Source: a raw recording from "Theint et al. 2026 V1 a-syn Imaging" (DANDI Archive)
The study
Thy1-jRGECO1a mice received alpha-synuclein pre-formed fibrils, which seed aggregates, or a control solution in primary visual cortex (V1), and were imaged awake over the following months as a model of early Lewy body dementia. Spontaneous and visually evoked activity were recorded.

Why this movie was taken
It is one of many recordings in the collection, not chosen for what it shows. The mouse is head-fixed before a black screen, 4 months after injection; the file does not say which injection it got. Two-photon imaging, upper layers of V1. Left: jRGECO1a fluorescence (shown in grey), brighter when neurons and their processes fire; it does not report aggregates. Right: same field as dF/F against each pixel's 30th percentile, black 0% to white +73%; faint flickering grain is photon noise. The 59.6 s excerpt has 150 frames, each averaging four raw frames (10 Hz), so about 0.4 s apart. Pixels 1.1 µm; each panel about 0.4 mm wide. Frames were aligned in-plane and smoothed; motion in depth remains and bleaching is uncorrected. Orientation may be rotated or mirrored.

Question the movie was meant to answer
Without visual stimulation, which cells or processes change in brightness, when, and how often?

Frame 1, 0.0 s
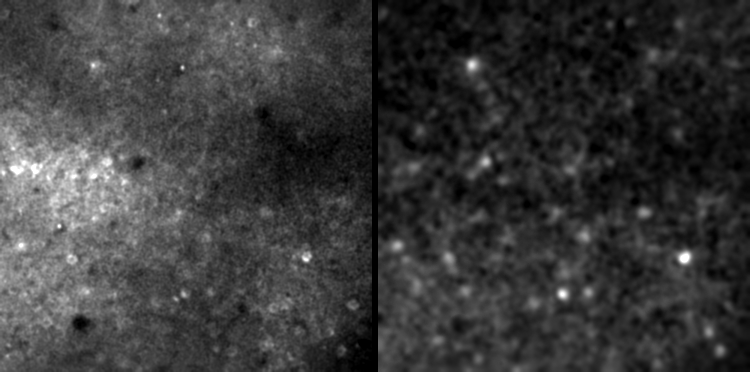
The tissue is the upper-layer circuit of mouse V1, where excitatory pyramidal neurons, the main cells that Thy1 lines label, exchange recurrent input within a dense mesh of dendrites and axons. When a neuron fires, calcium enters through voltage-gated channels and binds jRGECO1a. The sensor brightens within tens of milliseconds, and in Thy1-jRGECO1a V1 its signal halves within about 110-180 ms of the last response (PMC6181368), so it reports spiking indirectly and a brief burst can come and go within one or two frames. Several somata appear as small rings because the sensor fills the cytoplasm and is largely excluded from the nucleus. The haze between them is neuropil, and the dark round gaps are probably vessels in cross-section. The broad shaded area is probably cortex beneath a surface vessel, so its dimness need not mean silence.

With the screen black, activity must come from internal drive: recurrent input, thalamic and long-range input, and arousal state. The recording asks how often, and how synchronously, cells fire in this regime. Seeded alpha-synuclein could alter that, but this animal's injection is unknown.

At this moment somatic activity is sparse. A few soma-sized spots stand well above their own baselines, the strongest coinciding with a ring-shaped cell body, while the neuropil is only modestly raised, by about a tenth. These cells probably fired just before or during this frame, but one frame cannot separate brief transients from sustained elevation.

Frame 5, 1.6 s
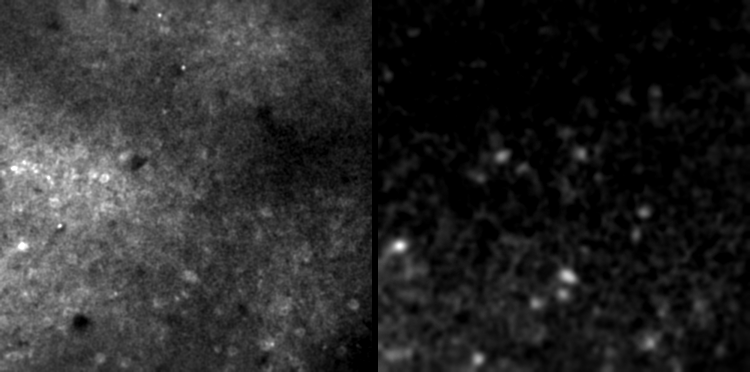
Different neurons take turns firing, and no population-wide burst appears, although more somata than usual overlap from 0.4 to 1.2 s. One soma in the right-central field peaks at 0.4 s and fades over roughly the next second. A single brief burst would clear faster in these mice, so this cell probably keeps spiking at a falling rate. In the lower field, one soma climbs to a peak at 1.2 s and declines by 1.6 s as another brightens beside it. The cell near the left edge peaks at 0.4 and 1.2 s with a dip between, suggesting repeated bursts.

The strongest ring-shaped cell at 0.0 s drops to less than half by 0.4 s and partly returns at 0.8 s. The sensor is fast enough for these to be two short bursts, and slight depth motion is the alternative.

At 1.6 s the neuropil falls from about 8% to 2% above baseline while bright puncta and vessel gaps look much as before. A drop in pooled input is therefore the simpler reading, and it leaves several somata still raised, so the network is not silent.

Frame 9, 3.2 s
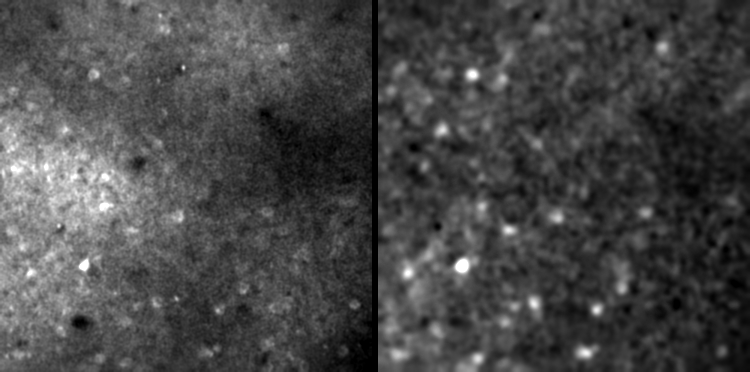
Neurons continue to fire in turn until 2.8 s. Then many somata and the surrounding neuropil brighten together within one 0.4 s step. In the lower field, the soma that had come up by 1.6 s stays high at 2.0 s and fades by 2.8 s while a neighbour peaks, a sequence that suggests separate short bursts. The left-edge cell declines as the one just below it rises, and an upper-left soma appears at 2.8 s.

At 3.2 s the neuropil lifts across almost the whole field, and a lower-left cell becomes the brightest. Shared input, perhaps with a change in arousal, could do this, since neuropil signal pools many dendrites and axons. But new rings appear, small bright puncta dim and vessel gaps change shape, so the imaging plane has probably moved as well. Some of these cells may have come into focus rather than fired. The rise is only a candidate network event, and whether it decays over the next second without another shift will help decide.

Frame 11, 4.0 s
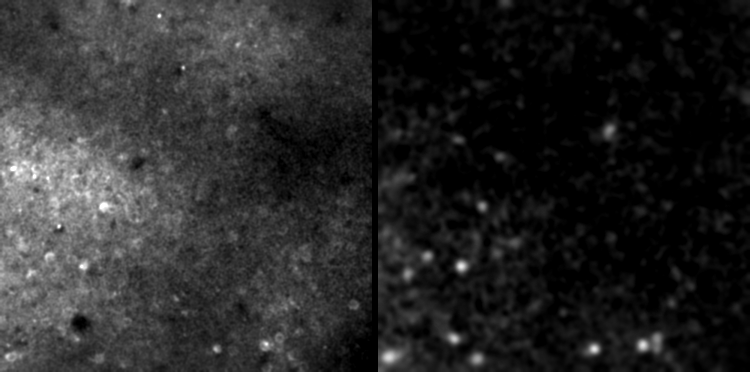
The field-wide rise ends abruptly: the neuropil is about 18% above baseline at 3.2 s, 15% at 3.6 s and back at baseline by 4.0 s. That speed does not argue against firing. In Thy1-jRGECO1a V1, somatic signals halve within about 110-180 ms (PMC6181368), so a shared burst that ends soon after 3.6 s can largely disappear in one 0.4 s step. Raised somata fall with it, from roughly 20 to 30 of some 260 tracked at 3.2 s to about ten at 4.0 s.

The tissue also moved. Two bright puncta, probably non-responsive sensor deposits of the kind jRGECO1a leaves in lysosomes (PMC4846379), lose about half their brightness at 3.2 s and recover by 4.0 s. Movement by the mouse could shift the brain and raise arousal together, so a real network event with a recruited count distorted by focus is the best reading, though no behaviour was recorded here.

Some neurons are easier to read. The brightest lower-left cell persists through 3.6 s and is dimmer at 4.0 s, compatible with a burst followed by calcium clearance. Its neighbour brightens at 3.6 s and then dims, probably a separate burst. A lower-right soma, bright at 3.6 s, is still elevated at 4.0 s. Some upper-left somata had already faded by 3.6 s, before the neuropil collapsed.

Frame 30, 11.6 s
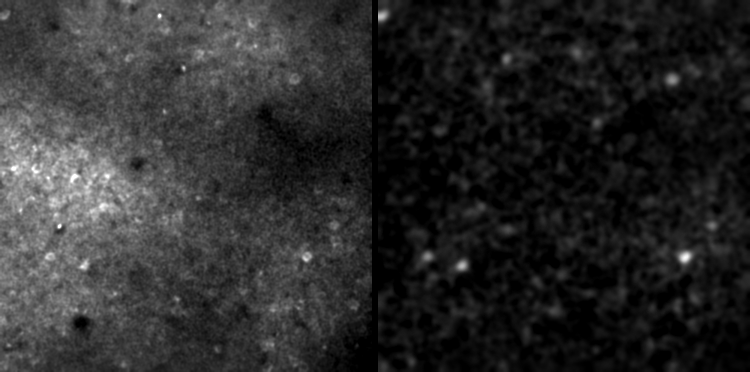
Firing moves from one small set of neurons to another, but one lower-left soma keeps coming back. Bright at 4.0 s and near baseline at 5.2 s, it rises briefly at 6.0 s, peaks at 7.2-7.6 s, dips by 8.4 s, peaks again at 8.8 s, mostly fades by 10.0 s and rises once more at 11.6 s. These are separate episodes of spiking, since calcium would otherwise clear within about a second. A left-central soma above it is raised at 7.2-7.6 s and again at 8.8-9.2 s, dipping in between with it, so the two probably share input; it is gone by 10.0 s while the lower cell is faintly raised, so they are not locked together.

At 7.2 s roughly ten to fifteen somata and the neuropil rise together, the neuropil by about 9%. Several bright puncta dim in the same frame, so tissue motion accompanies this small event and may change which cells are seen.

Other cells appear only briefly: two lower-left neighbours stand out at 4.8 s, and two central somata at 5.2 s are gone by 6.4 s. Between 10 and 11.2 s almost no soma is raised. At 11.6 s a ring-shaped right-hand neuron becomes the brightest, with landmarks steady, so it probably fired.

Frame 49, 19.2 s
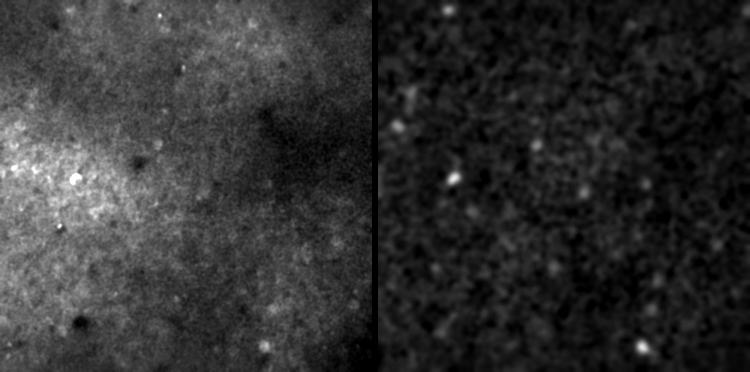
Activity keeps passing between small groups of neurons, and the neuropil again rises and falls as a whole. The lower-left soma has a last strong episode at 12.0 s and is only weakly elevated at 15.2 s, so its run of repeated bursts seems to have ended. A central soma then fires twice: it is strong at 16.0 s, back near baseline at 16.8 s, strong again at 17.6 s and low by 18.0 s. Two touching lower-right somata are weakly raised together at 15.2 and 16.8 s and gone by 18.0 s, so they may share input.

The neuropil is about 9% above baseline at 14.0 s and below it by 15.2 s. Bright puncta keep their intensity across that drop, so a fall in pooled input is more plausible than a focal change, although blood volume is not excluded.

At 18.8 s the neuropil is raised again and a pair of left-edge somata fires with other cells. A left-central neuron whose lit cytoplasm forms a crescent brightens then too and is the strongest soma at 19.2 s. Its bright part spreads, but the dark notch on one side remains and landmarks hold steady, so spiking explains it better than a plane moving through the cell.

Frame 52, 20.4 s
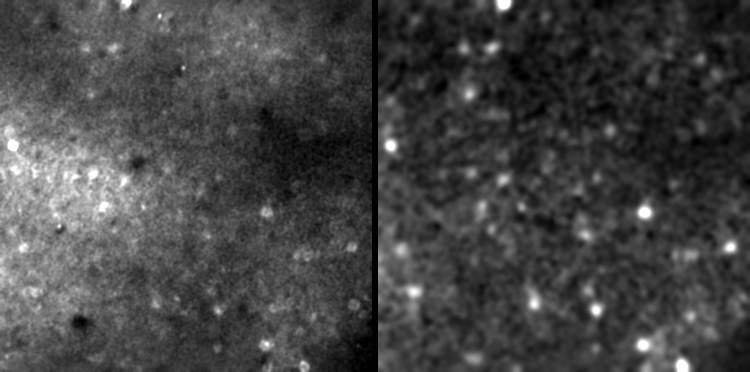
Many neurons become bright together at 20.4 s, the best candidate so far, with the rise at 3.2 s, for a synchronous burst. Some 20 to 25 of about 260 tracked somata, at the top and left edges, in the right-central field and along the lower field, are raised at once, several times the number typical of a quiet moment, and the neuropil climbs from about 5% to 15% above baseline. Shared recurrent or long-range input could recruit this scattered subset without driving every cell.

The tissue moves around the same time: bright puncta dim at 19.6 s, mostly recover at 20.0 s and dim again at 20.4 s. Movement and arousal may therefore have come together, and the focal change may add or hide cells.

Not all cells start at once. One lower-central soma is already strong at 20.0 s, and a left-central soma has been rising since 19.6 s. A lower-right soma, bright at 19.6 s, halves at 20.0 s and is bright again at 20.4 s, compatible with two bursts or with the focal change. The crescent-shaped left-central neuron of 19.2 s has dimmed by 19.6 s, when the plane shifts, so focus may contribute to that fall.

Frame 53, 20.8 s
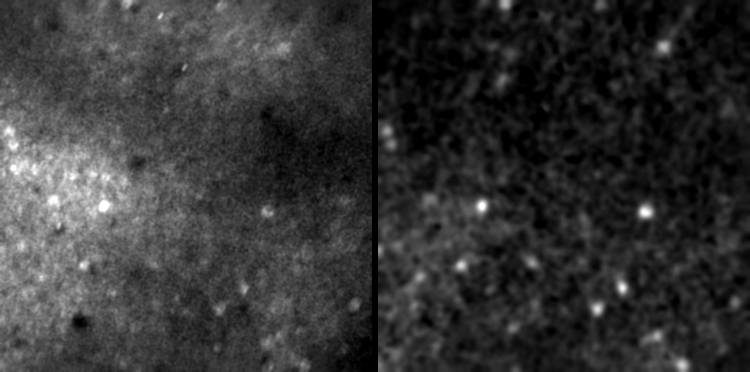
Roughly half of the neurons that brightened together at 20.4 s have dropped out, as expected after a brief shared burst. The right-edge and lower-left somata fall from about 70% to 20% above baseline in one 0.4 s step, which is well within the sensor's speed in these mice. The right-central and one lower-central soma stay strong, and the brightest soma, near the lower-right edge, falls by about half, so those cells probably spiked longer or later.

The left-central soma that has been rising since 19.6 s reaches its peak. It lies about 40 µm from the crescent-shaped cell that led at 19.2 s, so a different neuron now dominates this cluster.

The tissue is still moving: puncta look smeared, rings lose contrast and the fixed structure matches its usual pattern least well so far. Cells may therefore enter or leave the plane, and the newly bright somata in the upper right and lower field could be fresh bursts or newly in focus. The neuropil falls from about 15% to 8%, in keeping with the loss of active somata. The timing supports a short network event, while motion prevents an exact count.

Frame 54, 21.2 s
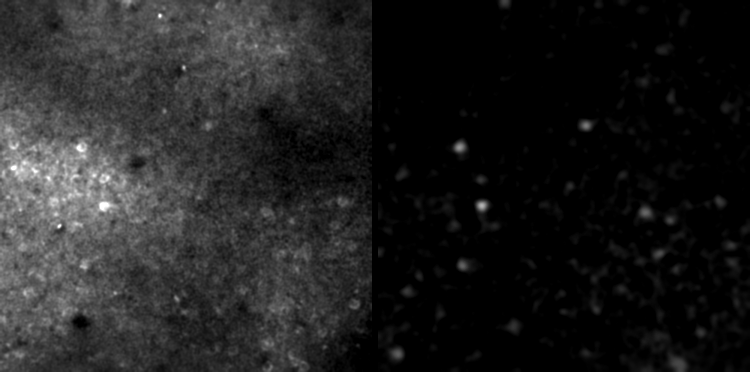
The network event ends: the neuropil falls from about 8% above to 4% below baseline within 0.4 s, and raised somata drop to about half their number at 20.8 s. A real loss of shared input is plausible, because jRGECO1a clears fast enough to show it. The tissue also steadies in the same step. Puncta smeared at 20.8 s become compact and regain their usual brightness, and ring-shaped somata reappear along the left and lower right, so part of the change is focus returning. A few active cells remain, so the circuit is quiet rather than silent.

The right-central neuron gives good evidence of real firing: it stays in view as a faint ring and drops to about a third of its 20.8 s level, as calcium clearance predicts. The left-central soma that peaked at 20.8 s dims less but follows the same course, and it stays bright even as other rings come back into focus, so it too probably fired. Two neighbouring lower-right somata and the upper-right one largely drop out. A left-hand ring and a central soma are newly raised, either firing or newly in focus.

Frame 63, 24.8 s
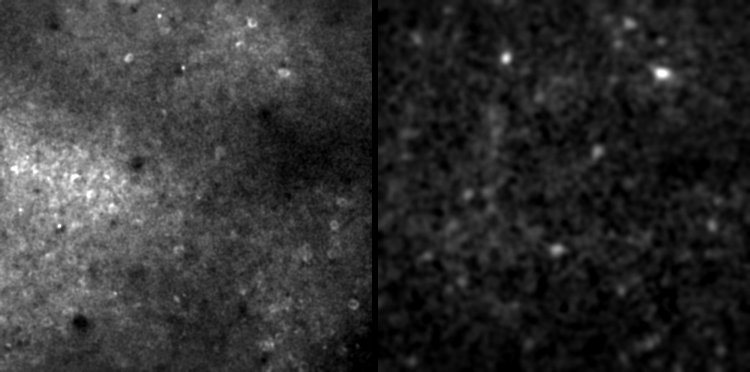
A few upper-right neurons dominate while the pooled neuropil signal stays near or below baseline for about three seconds. The first fires at 22.8-23.2 s, falls to near baseline by 24.0 s and fires again at 24.4 s; the second fires at 24.0 s and the third at 24.8 s. The cells lie within about 80 µm of one another, so shared local input is possible, but because the first cell returns between the other two this is not a simple one-after-another sequence. Landmarks are steady through most of it, which supports real firing. An upper-central soma is raised at 23.6 s, weakens, then brightens by 24.8 s, probably with a second burst.

The right-central neuron rebrightens with its neighbour at 21.6 s and both fade by 22.4 s, a second brief burst after the larger event. From 22.0 to 24.0 s only two or three somata are raised at a time, so both pooled and somatic activity are low.

At 24.8 s the neuropil rises broadly to about 7% above baseline and about ten somata stand out. Two puncta dim by a quarter, so a slight focal change is possible, but increased shared input is the likelier main cause.

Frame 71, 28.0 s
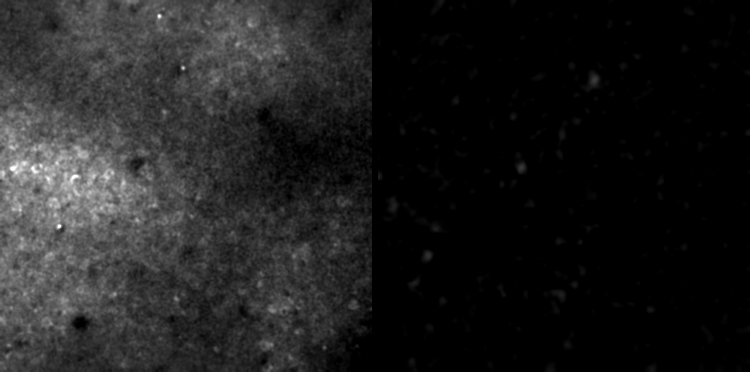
Individual neurons keep taking turns while the neuropil rises and falls twice, ending below baseline almost everywhere at 28.0 s. The upper-central and third upper-right somata fade from 25.2 s, but the lower-central one stays bright, so their shared elevation at 24.8 s was not one locked burst.

A lower-right soma shows the longest bout: it is raised at 25.6 and 26.0 s, holds at a somewhat lower level at 26.4 and 26.8 s, and is back near baseline by 27.2 s. Calcium would clear faster than that plateau, so it probably keeps spiking for over a second and then stops. A central soma becomes the brightest at 26.4 s and loses more than half of its signal in the next step, an ordinary decline for this sensor after a brief burst. About a dozen somata are raised with it as the neuropil climbs, a small group event. The third upper-right cell returns at 26.8 s, probably by firing again.

The neuropil declines from 26.8 s, and by 28.0 s almost no soma is raised. Bright puncta and vessel gaps keep their full contrast, so this looks like a genuine lull in pooled and somatic activity, rather than loss of focus.

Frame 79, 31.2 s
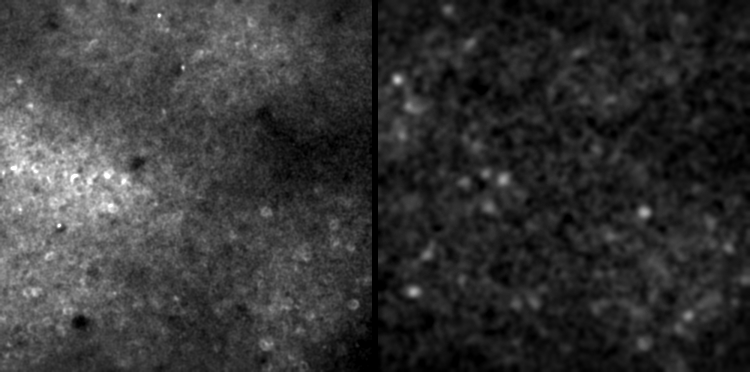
One upper-right neuron, the third of the group that fired near 24.8 s, fires again while the surrounding neuropil climbs slowly, so this cell's activity is not simply following the pooled signal. Its soma is already strong at 28.8 s with the neuropil near baseline, peaks at 29.6 s, is dimmer at 30.0 s and is close to baseline by 30.4 s. Its outline stays visible as it dims, which fits nearly a second of spiking followed by calcium clearance.

The neuropil stays near or below baseline until 29.2 s, then climbs in steps to about 9% above it at 31.2 s. That gradual recovery could reflect returning recurrent or long-range input, perhaps with arousal; blood volume could also contribute.

At 31.2 s scattered somata brighten at the left edge, in the left-central cluster, lower left and right-central field, some nine in all after several seconds with two to four. Shared recruitment is the likelier reading. One punctum has dimmed by about a fifth, so a slight focal change may help some of these cells into view.

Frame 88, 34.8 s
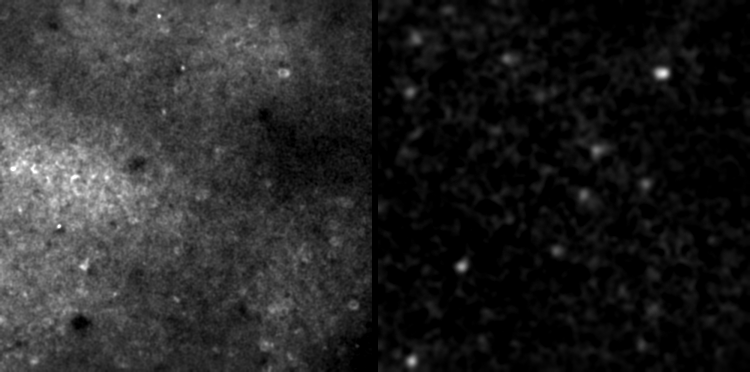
The circuit enters a sustained active spell: from 31.6 to 33.2 s about 13 to 18 of some 260 tracked somata are raised in every frame, with neuropil held near 9% above baseline. The members change quickly. The right-central neuron leads at 31.6 s, a lower-left soma beside the large vessel gap at 32.0 s, lower-central cells at 32.4 s, and a right-edge soma, an upper-right cluster and a left-central soma beside a small vessel at 32.8 s. Each fades within about a second, so shared drive, perhaps arousal, seems to raise firing broadly while different cells take turns within it. Landmarks dim only slightly, so focus is unlikely to be the main cause.

By 33.6 s few somata are strong although the neuropil is still raised; it then declines in steps, first in the lower field, reaching baseline at 34.8 s. Steady puncta at the end make falling input more likely than depth motion. An upper-right soma and a lower-left one, both raised at 34.4 s, brighten further by 34.8 s against that fall. They probably fired, so low neuropil again does not mean silence.

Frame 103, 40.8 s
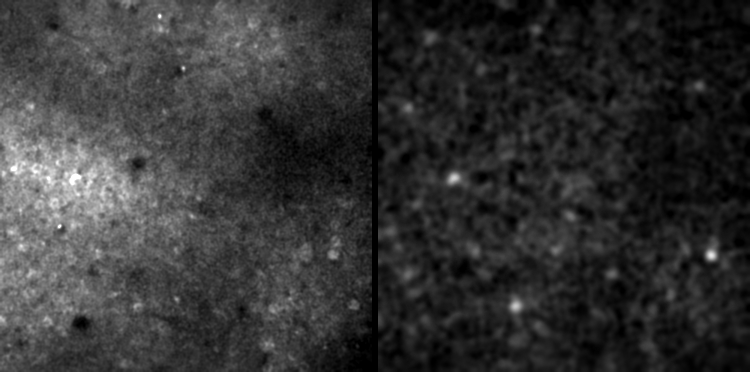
Two sets of neurons take turns, one with and one against the pooled signal. A left-central soma and a lower-left one are active together twice, at 36.4-36.8 s and again at 39.6-40.0 s, both times as the neuropil is rising or raised. Bright puncta hold their intensity at most of these moments, so repeated shared input is the likelier reading. The lower-left soma that was bright at 34.8 s is near baseline by 35.6 s and returns at 38.4-38.8 s as the neuropil falls below baseline. Landmarks keep their contrast then too, so this cell probably fires on its own schedule. A neuron near the upper-right edge also fires a clear burst at 36.0 s that takes about a second to fade.

At 40.0 s about a dozen scattered somata are raised together with the neuropil, a modest group event, and most have faded by 40.8 s, in keeping with calcium clearance. By then the neuropil is about 8% above baseline and a lower-central and a lower-right soma stand out. The crescent-shaped left-central neuron has brightened since 40.0 s with its dark notch still visible, so firing explains it more simply than a change of focus.

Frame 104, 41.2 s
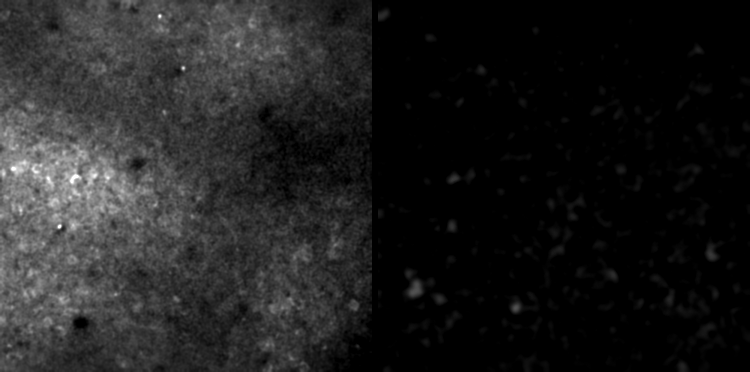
The pooled neuropil signal falls from about 8% above to 4% below baseline within 0.4 s, and most raised somata go with it. Puncta and vessel gaps look alike before and after, so the plane has probably not moved much. The sensor is fast enough to show a real fall in shared input this quickly, and a brief network lull is the simplest reading.

The lower-central and lower-right somata, both strong at 40.8 s, drop to about a quarter to a third of that level and stay slightly above baseline, which is what residual calcium after a burst should look like. The left-central neuron dims as well. It keeps its crescent outline in both frames, with less bright cytoplasm in the second, so its change is one of intensity and does not show refocusing.

A lower-left soma stands out more as its surroundings dim, but its own signal barely changes, so it need not have started firing.

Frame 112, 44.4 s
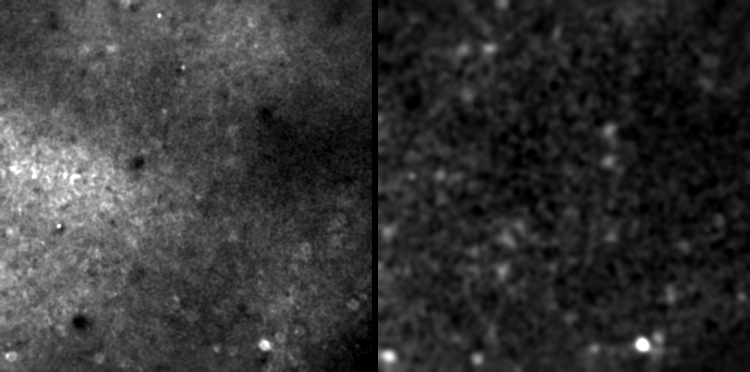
A left-edge neuron fires twice and outlasts the neuropil around it, between two brief population rises. Its soma is raised at 42.0 s, weaker at 42.4 s, strongest at 42.8 s, dimmer at 43.2 s and gone by 43.6 s. Because it peaks as the neuropil is falling and is still visible when the neuropil is below baseline, calcium entry followed by clearance explains it better than the pooled signal does.

The neuropil rises broadly at 42.0-42.4 s and again at 44.4 s, with low periods between. Each rise brings about ten scattered somata, including a top-field cell at 42.0 s and left-central and lower-left cells at 42.4 s that have faded 0.4 s later, as brief bursts should. Some puncta dim slightly at 42.0 s, so a small focal change may add to that first group.

At 44.4 s a lower-field soma jumps from baseline to become by far the brightest, with a lower-left edge cell beside the same border of the field. Bright puncta keep their intensity, but several rings nearby change at once, so a small shift of the plane is likely. The rings stay much dimmer than the two somata, so strong spiking probably accounts for most of their signal. The faint lower-left soma of 41.2 s is gone by 41.6 s.

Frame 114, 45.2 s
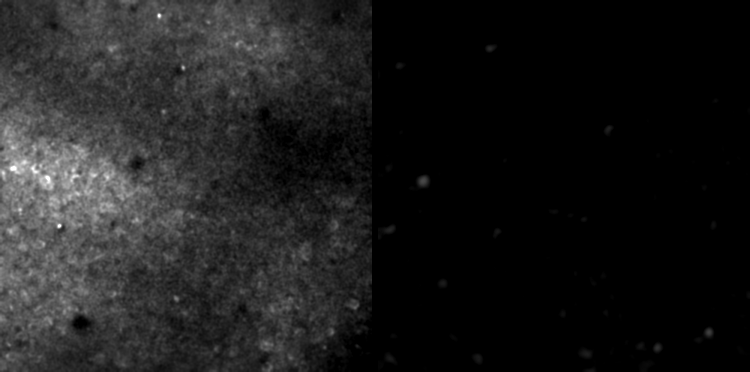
The lower-field neuron's surge looks like real spiking followed by calcium clearance: its soma falls to about half or less by 44.8 s and is near baseline by 45.2 s, while its ring stays recognisable. That pace suits jRGECO1a in these mice, so no loss of focus is needed. Two lower-left somata are active with it: the one at the corner fades from 44.4 s, while its neighbour peaks at 44.8 s, when another lower-field cell and a central soma also reach their highest level. The group is therefore loosely recruited over about 0.4 s, not fired in one step.

The neuropil falls first in the upper and right parts, then to about 10% below baseline almost everywhere by 45.2 s, the lowest level so far. Bright puncta hold their intensity throughout, so a true drop in pooled input is likely. It comes just after a burst, as if the local circuit were briefly less driven or more inhibited, but inhibition is not reported here.

Two neighbouring left-central somata are raised at 44.8 s, but only one remains at 45.2 s. It probably kept spiking a little longer than its neighbour.

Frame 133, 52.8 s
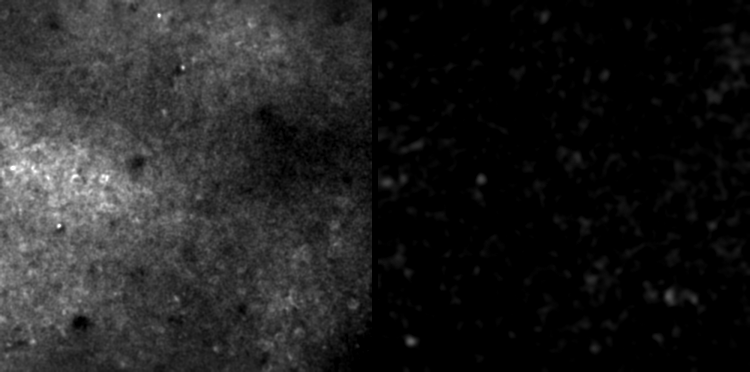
Lower-central neurons take over from one another in the clearest local recruitment of this interval. One soma fires at 45.6 s, drops back at 46.0 s, then climbs to a second peak at 47.6 s and fades by 48.8 s, a bout of about two seconds that must reflect continued spiking. At 48.8 s two close neighbours fire together just as it goes quiet, with a lower-left edge cell that stays strong until 49.6 s and many others, some 13 to 18 in all. Shared recurrent input probably helps, since a group of nearby cells lights within one 0.4 s step.

At that moment the neuropil is raised only in the lower half, while the upper half is below baseline. Landmarks are steady, so regional input is a reasonable reading, though tilt is not excluded.

From 50.0 to 51.2 s a soma beside a central vessel stays strong, a lower-left one peaks at 50.4 s and an upper-right one at 50.8-51.2 s, as the count of active cells rises again; a different left-central cell leads at 51.6 s. Another left-central ring brightens at 50.4 and 52.4 s until it looks filled, which intensity alone can produce. By 52.8 s activity has sunk to a few weak somata, including a lower-right pair.

